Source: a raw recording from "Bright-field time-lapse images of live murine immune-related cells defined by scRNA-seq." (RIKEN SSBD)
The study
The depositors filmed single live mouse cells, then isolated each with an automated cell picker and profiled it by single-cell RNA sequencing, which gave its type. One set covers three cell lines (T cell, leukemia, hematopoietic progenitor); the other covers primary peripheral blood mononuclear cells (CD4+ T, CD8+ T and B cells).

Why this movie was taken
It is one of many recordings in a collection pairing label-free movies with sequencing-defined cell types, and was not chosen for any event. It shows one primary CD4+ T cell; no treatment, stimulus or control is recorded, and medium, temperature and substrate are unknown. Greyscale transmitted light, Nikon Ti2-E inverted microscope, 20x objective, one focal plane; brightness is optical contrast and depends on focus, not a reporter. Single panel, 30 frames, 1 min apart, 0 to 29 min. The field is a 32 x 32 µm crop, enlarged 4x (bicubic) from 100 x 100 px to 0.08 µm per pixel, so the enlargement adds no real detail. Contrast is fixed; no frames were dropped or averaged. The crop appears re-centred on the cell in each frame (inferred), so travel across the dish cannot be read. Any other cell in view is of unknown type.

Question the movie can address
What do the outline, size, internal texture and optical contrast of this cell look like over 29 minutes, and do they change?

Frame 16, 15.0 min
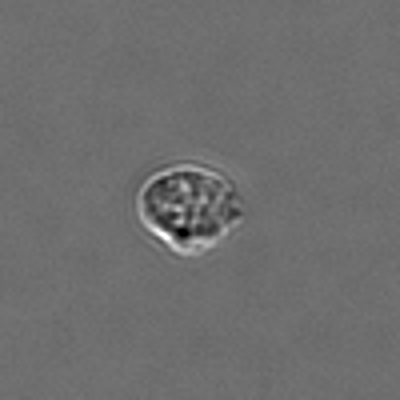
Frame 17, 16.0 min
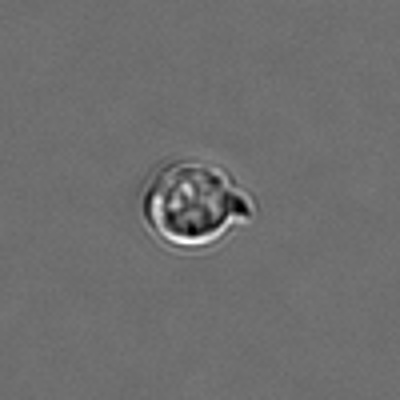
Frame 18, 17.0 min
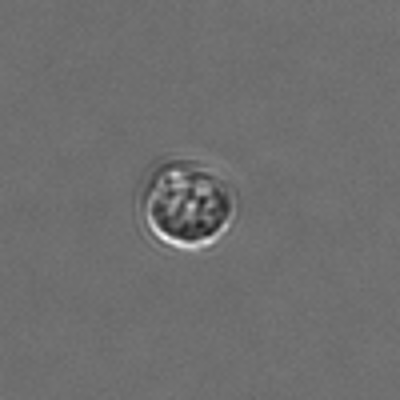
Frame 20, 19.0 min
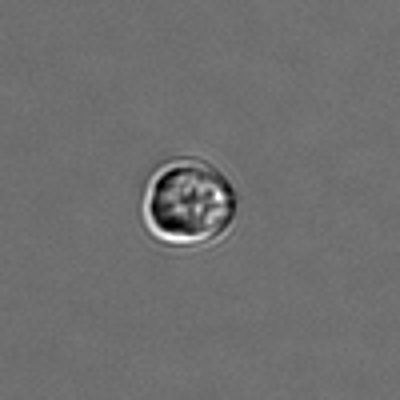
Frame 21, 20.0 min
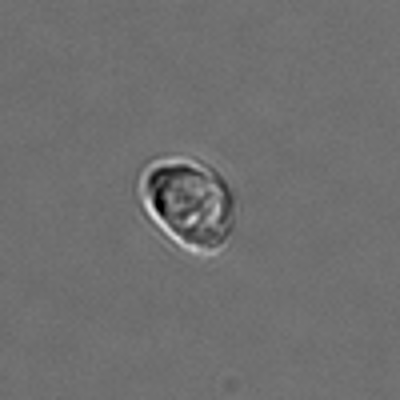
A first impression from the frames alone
A rear-side surface event follows the hook and lasts about three minutes. Seen: at 16 min, the hook at the front coincides with a thin outer contour and dark crescent outside the bright rear rim, almost diametrically opposite. At 17 min the rear-upper flank is pale and its rim broken; at 18 min it has narrowed to a dark-spotted notch; by 19 min it is sealed. Most other clear deformations lie on the forward half, and the rear rim is usually the thickest and brightest. Inference: the cell may briefly have had two linked ends, with a rear membrane skirt or tail being released, retracted and resealed. This is more ordered than random surface noise.

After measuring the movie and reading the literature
T cell's rear outline fades briefly, then returns
For about three minutes the bright outline at the back of one living T cell dims, turns dark outside and then returns; this fits a cell rocking through the plane of focus better than a tail letting go in step with the hook at the front, but a single focal plane cannot prove it.

No focus stack exists, so the test that would settle the cause cannot be run. What follows is one cell, one described event and one weaker repeat.

The event is seen. The T cell's edge is drawn by refraction, usually a bright ring around a dark body. At 16 min, when a hook stands out to the right, the left edge gains a dark outer crescent; at 17 min the upper-left edge is pale, at 18 min a narrow break remains, at 19 min the ring is whole. Rear-upper polarity, 34 to 117 before, reads -40, -19, 11, then 66.

The link to the hook is not supported. Only 1 of 2 rear episodes has a hook; only 1 of 4 large front projections has the rear event; projection size and rear polarity do not correlate. The repeat at 28 min is weaker (z -2.8 against -5.0). Reversed edges elsewhere on the outline are ordinary here: some 60-degree stretch is reversed in 30 of 30 frames. Two other T cells share the same brightest side.

The best reading is rocking through focus. A simulated cell flips polarity within about 4 um of defocus, and a tilted ellipsoid can reverse one edge while the other stays bright outside. That predicts a see-saw, which this cell shows: rear and opposite edges are anticorrelated (-0.66; -0.53 without the event frames), and the opposite edge is near its maximum at frames 17, 18 and 29. A nearly round CD8 cell, 6_58, shows the same crescents, pale flanks and breaks while its focus state changes, with no hook.

Several results cut the other way. The see-saw is absent in both other bright-rim cells tested, 4_14 and 3_7, and the axis was chosen after seeing the data. A raised or lowered lobe also reverses one edge in simulation, so a small rear bleb remains possible. Smooth tilt does not explain the narrow notch at frame 19. The see-saw would also fit two linked ends. A rolling cell cannot be excluded, because the texture changes too much to follow, although the method recovers synthetic rotations.

The flat single-plane recording could itself produce the appearance. Enlargement leaves the notch only a few original pixels wide.

The record reports nothing like this and no associated paper was found. The nearest opened work describes leading-edge blebs in Arp3-depleted T cells; unstable uropods are known under nocodazole, and focus-dependent edges are standard. Nothing firm is left as new.

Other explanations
1) Real small bleb or fold on the rear-upper surface, unrelated to the hook: about 24%. For: local; notch at frame 19; a lobe reproduces a one-sided flip; 4_14 frame 25 is a bleb, pale inside with a dark outer contour. Against: area at frames 18-19 (48.5, 53.2 um2) within the movie's 44-59; does not predict a see-saw outside the event.
2) Two linked ends, rear skirt or tail released and resealed (first reader): about 5%. For: near-opposite at frame 17; opposite edges anticorrelated. Against: 1 of 2 rear episodes has a hook, 1 of 4 large front projections has the rear event, projection size does not correlate with rear polarity.
3) Former front site rotated backward: about 5%, cannot be run. The matcher recovers synthetic rotations of 70, 120 and 150 deg (r 0.97-1.0), but real neighbouring frames (interior r 0.43-0.65) do not beat unrelated frames (0.37-0.71).
4) Noise, splice or whole-frame focus jump: about 1%.

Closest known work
Nearest opened: PMC7028084 (passages): transient balloon-like blebs of Arp3-knockdown mouse cytotoxic T cells seen in bright field; expansion about 19 s, retraction about 32 s, always at the leading edge. Same: primary mouse T cells, brief surface events, bright field. Differs: knockdown CD8 effectors, leading edge, none in controls. Left as new: only an unproven rear-side episode in one unstimulated CD4 cell; nothing established.
PMC2808253 (passages): nocodazole-treated CCRF-CEM T cells lose a stable uropod, bleb and turn often. Differs: drug, human line, chemokine, ICAM-1.
PMC3850979 (passages): bright-field blood progenitors imaged 18 um below focus become dark bodies with a bright halo. Differs: deliberate whole-field defocus.
PMC2760782 (passages): intensity inside cells varies with focus.
PMC6065389 (opened): no passage matched. PMC3808352, PMC3619129, PMC11520405: abstracts' openings only.

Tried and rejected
First rotation test failed its control (recovered 6 instead of 70 deg) and was discarded; the rebuilt one passed controls but cannot track this cell. Oblique illumination in the simulation gave no asymmetry, so the shared 215-deg bright side is unexplained. Projection versus rear polarity: null. Reversal at any angle was useless as an event detector (30 of 30 frames at 60 deg in the main movie). Using 270-15 deg as the opposite edge overlaps the hook; 285-345 deg avoids the hook's angle and gives the same result. The axis tested was chosen after seeing the data.
Raw-data processing: 4x bicubic enlargement adds no detail, so the notch is only a few original pixels; per-frame re-centring hides travel but edge polarity is measured from the edge itself; no averaging or dropped frames are recorded. One focal plane flattens height into contrast, which could itself produce the appearance. Clipping at 0 and 255 makes extreme values lower bounds.

